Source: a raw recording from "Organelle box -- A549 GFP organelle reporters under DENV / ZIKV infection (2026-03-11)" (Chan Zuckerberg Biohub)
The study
Live A549 human lung adenocarcinoma cells, each well carrying one GFP-tagged organelle marker, were imaged in 3D on a spinning-disk confocal every 6 h, in two uninfected wells, one Dengue-infected well and one Zika-infected well per marker.

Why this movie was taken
It is one uninfected control field (well B4) of many in a systematic collection, not chosen for what it shows. Left panel: GFP-tagged RPL36, a marker for ribosomes, as a maximum projection that may not span the cells' whole depth; gamma 0.7, fixed contrast, brightest parts can saturate. Right panel: label-free phase of the same field, one plane, reconstructed from brightfield. Scale 0.353 µm per pixel. Only 4 frames, at 0, 6, 12 and 18 h after the first frame; filming began a few hours after virus was added to the infected wells. Cells can move, divide or detach unseen between frames. No correction for bleaching, drift or focus was added. Fields of one well may overlap.

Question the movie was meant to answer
Without virus, how are the RPL36 signal and the cells' shape, number and arrangement distributed, and do they change over 18 h, as a baseline for the infected wells?

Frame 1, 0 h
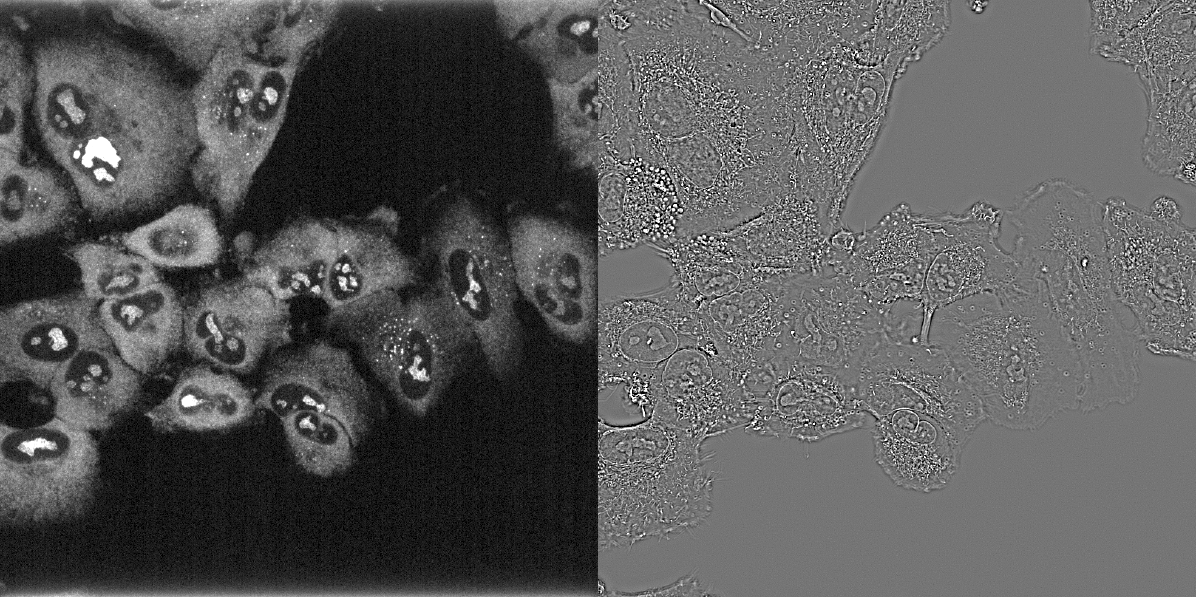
A549 cells, an epithelial line from lung adenocarcinoma, carry a GFP tag on RPL36, a protein of the large (60S) ribosomal subunit. Ribosomal proteins are known to be made in the cytoplasm, imported into the nucleus and built onto new rRNA in the nucleolus; the subunits are then exported to translate. The marker therefore shows both ends of that route, but not its rate: in HeLa cells, ribosomal proteins are made in excess and the surplus is degraded in the nucleus (PMC1885954). The experiment asks how stable this pattern and the cell layer are without virus, as a baseline for Dengue and Zika wells.

Most cells look equipped for ribosome production: RPL36 fills the cytoplasm, spares the nucleoplasm and concentrates in one to several irregular, lobed nucleoli. Nucleolar size and brightness vary widely between neighbours. At least three cells reach saturation, so brightness there cannot be ranked. The largest of them, in the upper island, holds two nuclei pressed together, each outlined in phase; one has a dim nucleolus and the other a saturated cluster. A small, bright-bodied cell lacks a clear nucleolus and has a blurred nuclear border, perhaps because of its height or cell-cycle stage. Some cells also hold bright cytoplasmic specks of unknown nature, possibly tagged-protein aggregates or lysosomal material.

The cells form loose, touching islands with thin spread margins; about a third of the substrate is bare, leaving room to migrate and divide. I see no clear mitotic figure.

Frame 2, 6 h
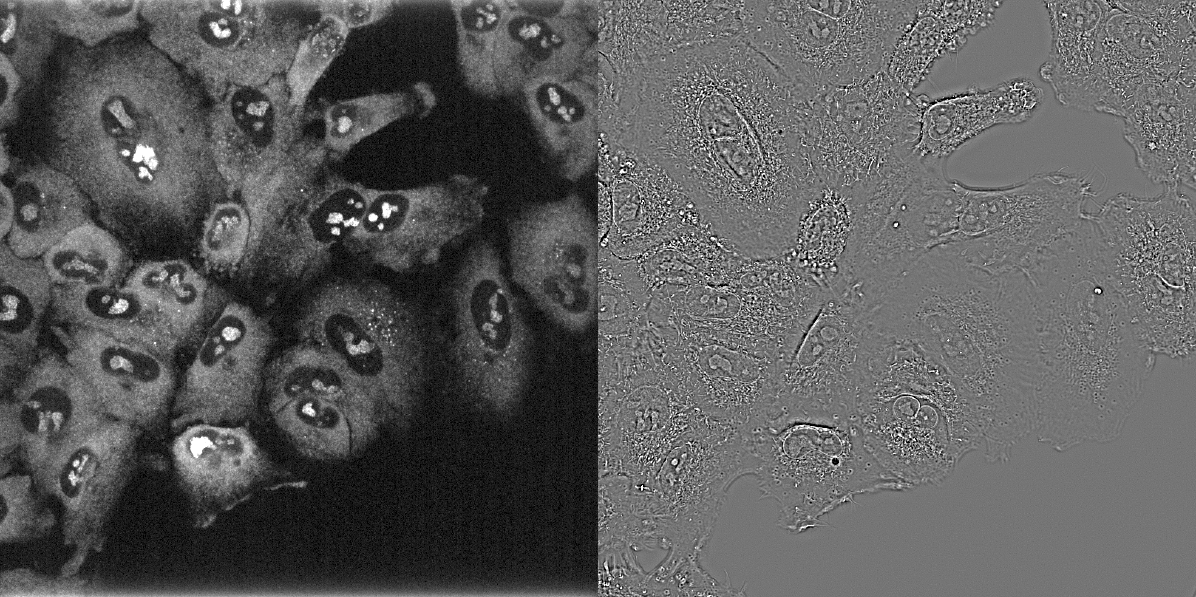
The islands are spreading and merging while RPL36 keeps its distribution: it still fills the cytoplasm, spares the nucleoplasm and concentrates in nucleoli, as expected if ribosome production carries on. Bare substrate has dropped from about 36% to 22% of the field, and more cells now occupy it, notably along the left side and the upper gap, where a narrow cell with a ruffled tip reaches over bare substrate. Entry from outside and unseen divisions could both contribute; no mitotic figure is visible. The bright cell at the island's lower margin, recognisable by its bilobed nucleus with one saturated nucleolus, has moved about 15 µm farther into the open area and carries a thin process, perhaps a trailing tail.

The large upper cell remains binucleate, with its two nuclei now aligned inside one oval outline in phase and a border still between them. Their nucleoli differ strongly in brightness, as before, so nucleolar RPL36 accumulation probably depends on the nucleus as well as the shared cytoplasm, unless two cells overlap.

If the small rounded cell below it is the earlier bright-bodied one, its nucleolus is now distinct, so its earlier blur was temporary. The specks persist in what is probably the same cell, now more widely spread.

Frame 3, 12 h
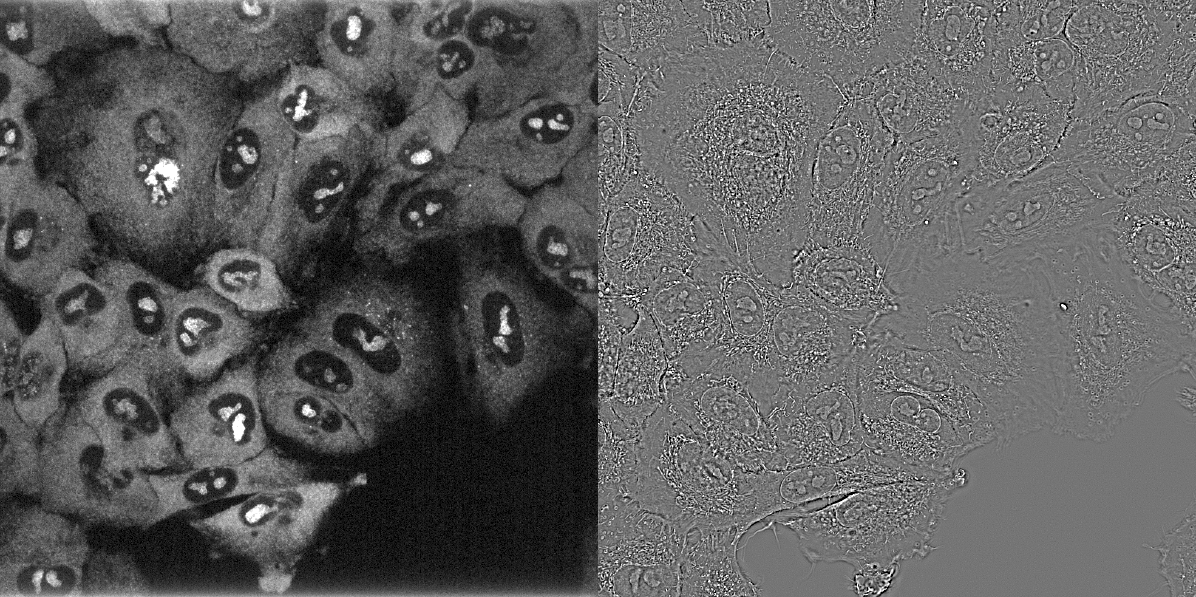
The cells are closing the layer by migrating and spreading, and RPL36 keeps its pattern without a field-wide change, still concentrated in nucleoli against dark nucleoplasm. Cells and their thin lamellae now cover the whole upper gap, and bare substrate is down to about 12% of the field, nearly all at the lower right. There, the cell with the saturated nucleolus has shifted outward and stretched beside a neighbour. The small bright-bodied cell, if the same one, has flattened and shows clear nucleoplasm around an elongated nucleolus, supporting height as a cause of its earlier blur.

At the left edge, two adjoining cells carry many small RPL36 specks instead of compact nucleoli. Sister cells rebuilding nucleoli after an unseen division could look like this, since nucleoli are known to re-form from small bodies after mitosis; overlying cytoplasm in the projection is an alternative. In the lower-left island another cell has an irregular, partly filled nuclear space and no compact nucleolus, perhaps because it is preparing to divide, or because cytoplasm overlies its nucleus.

The large upper cell is still binucleate: the border between its two nuclei remains clear in phase, although RPL36 now outlines the nuclei poorly. The dim and saturated nucleoli persist, the latter more ragged, with scattered fragments around it. Nucleolar reshaping, possibly before division, or overlying cytoplasm in a thicker cell could explain both changes.

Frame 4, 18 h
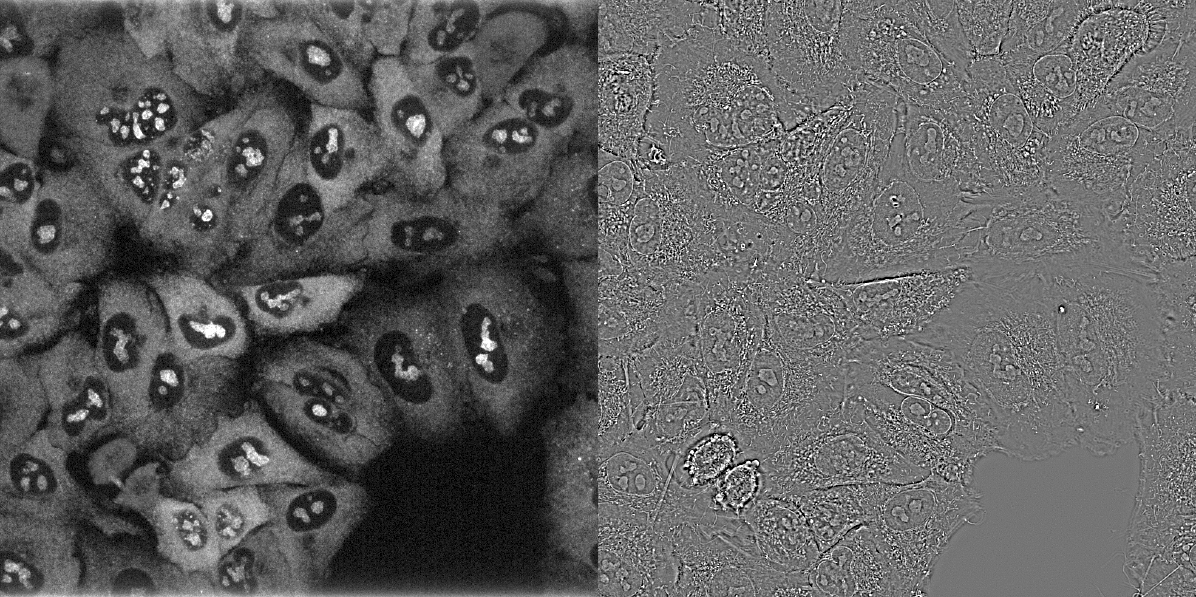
The layer is now visibly growing by division. At the lower left, two rounded cells lie side by side, each with even RPL36 and no nucleolus, and a bright streak between them resembles a midbody; this fits late cytokinesis, since nucleoli are known to disassemble in mitosis. Two more partly rounded cells, one near the upper edge with retraction-like fibres and one at the left edge, also lack nucleoli and show coarse clumps in phase that could be condensed chromosomes, so they may be mitotic.

Just below the dividing pair, two equally bright neighbours hold clusters of small nucleolar bodies. They are probably daughters of the bright cell with the saturated nucleolus, now rebuilding nucleoli, which strengthens the division reading of the specked pair at 12 h.

Where the large binucleate cell lay, several unequal nuclei now carry many small nucleoli, all of roughly similar brightness. The loss of the old dim-versus-saturated contrast suggests that the contents of the two nuclei mixed, as a shared mitosis would allow, and in other cancer lines most induced binucleate cells do enter mitosis (PMC3208627). An abnormal, perhaps multipolar, division is therefore the likelier reading, but nuclear fragmentation without division remains possible, and cell borders are unclear.

Elsewhere nucleolar RPL36 is maintained, while cells advancing from the right edge help narrow the bare area to about 6% of the field. Even uninfected, nucleolar fragmentation and loss occur, so neither alone would indicate infection.

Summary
Ribosomal proteins are known to be imported into the nucleus, built into subunits in nucleoli and exported to translate. RPL36-GFP fits this route at every time point: it fills the cytoplasm, spares the nucleoplasm and concentrates in nucleoli. It shows steady distribution, not the rate of ribosome production; in HeLa cells, surplus ribosomal protein is degraded in the nucleus (PMC1885954).

Around this steady pattern, the cell layer changes. At 0 h, loose islands border broad bare areas. By 6 h, cells have spread and extended into the gaps, one with a ruffled tip, and by 12 h they cover the whole upper gap. By 18 h bare substrate remains mainly at the lower right. Bare area falls from about 36% to 22%, 12% and 6% of the field. Nuclei rise from about 25 to about 45, counted by eye, through division, entry from outside, or both.

Direct signs of division come at 18 h, when a rounded pair without nucleoli suggests late cytokinesis. Neighbours with many small nucleolar bodies are probably rebuilding nucleoli after mitosis. No division was followed from start to finish.

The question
Partly answered. In this field, RPL36 keeps its cytoplasmic and nucleolar distribution from 0 to 18 h in most cells, with wide cell-to-cell variation; its median level over the cell-covered area stays within a few percent. Arrangement and number do change: islands merge into a nearly continuous layer and more cells occupy the field (compare 0, 12 and 18 h). Most cells stay flat and spread; rounding is clearest at 18 h and looks mitotic. The baseline is therefore a growing, migrating population, in which nucleoli can fragment or disappear without virus. Six-hour gaps, saturated nucleoli, uncorrected bleaching and one field prevent exact growth rates or intensity trends, and no infected well is shown here.

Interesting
1. The large upper cell holds two nuclei with a clear border between them from 0 to 12 h, one with a dim and one with a saturated nucleolar group; at 18 h several unequal nuclei with many small, similarly bright nucleoli occupy its place. Abnormal division of a binucleate cell is plausible, since the old contrast is lost as if nuclear contents had mixed; nuclear fragmentation is also possible. Confidence is low to moderate. Filming every few minutes with labelled histone and membrane would decide.

2. The cell with a saturated nucleolus, bilobed nucleus and bright cytoplasm (0–12 h) is replaced at 18 h by two equally bright neighbours. High RPL36-GFP may be inherited, reflecting tag expression rather than ribosome output. Confidence is moderate, as the link is inferred. Lineage tracking with nascent-rRNA labelling would test both.

3. Near the island's lower edge, two nuclei lie close together throughout, one curving over the other at first; they separate by about 3 µm at 12 h and are pressed together again at 18 h. A cell border runs between them, so these are probably two neighbours, one overlapping or partly wrapped by the other, rather than one binucleate cell. The lower nucleus is itself deeply cleft. Membrane labelling through the full depth would show whether one cell is enclosed.

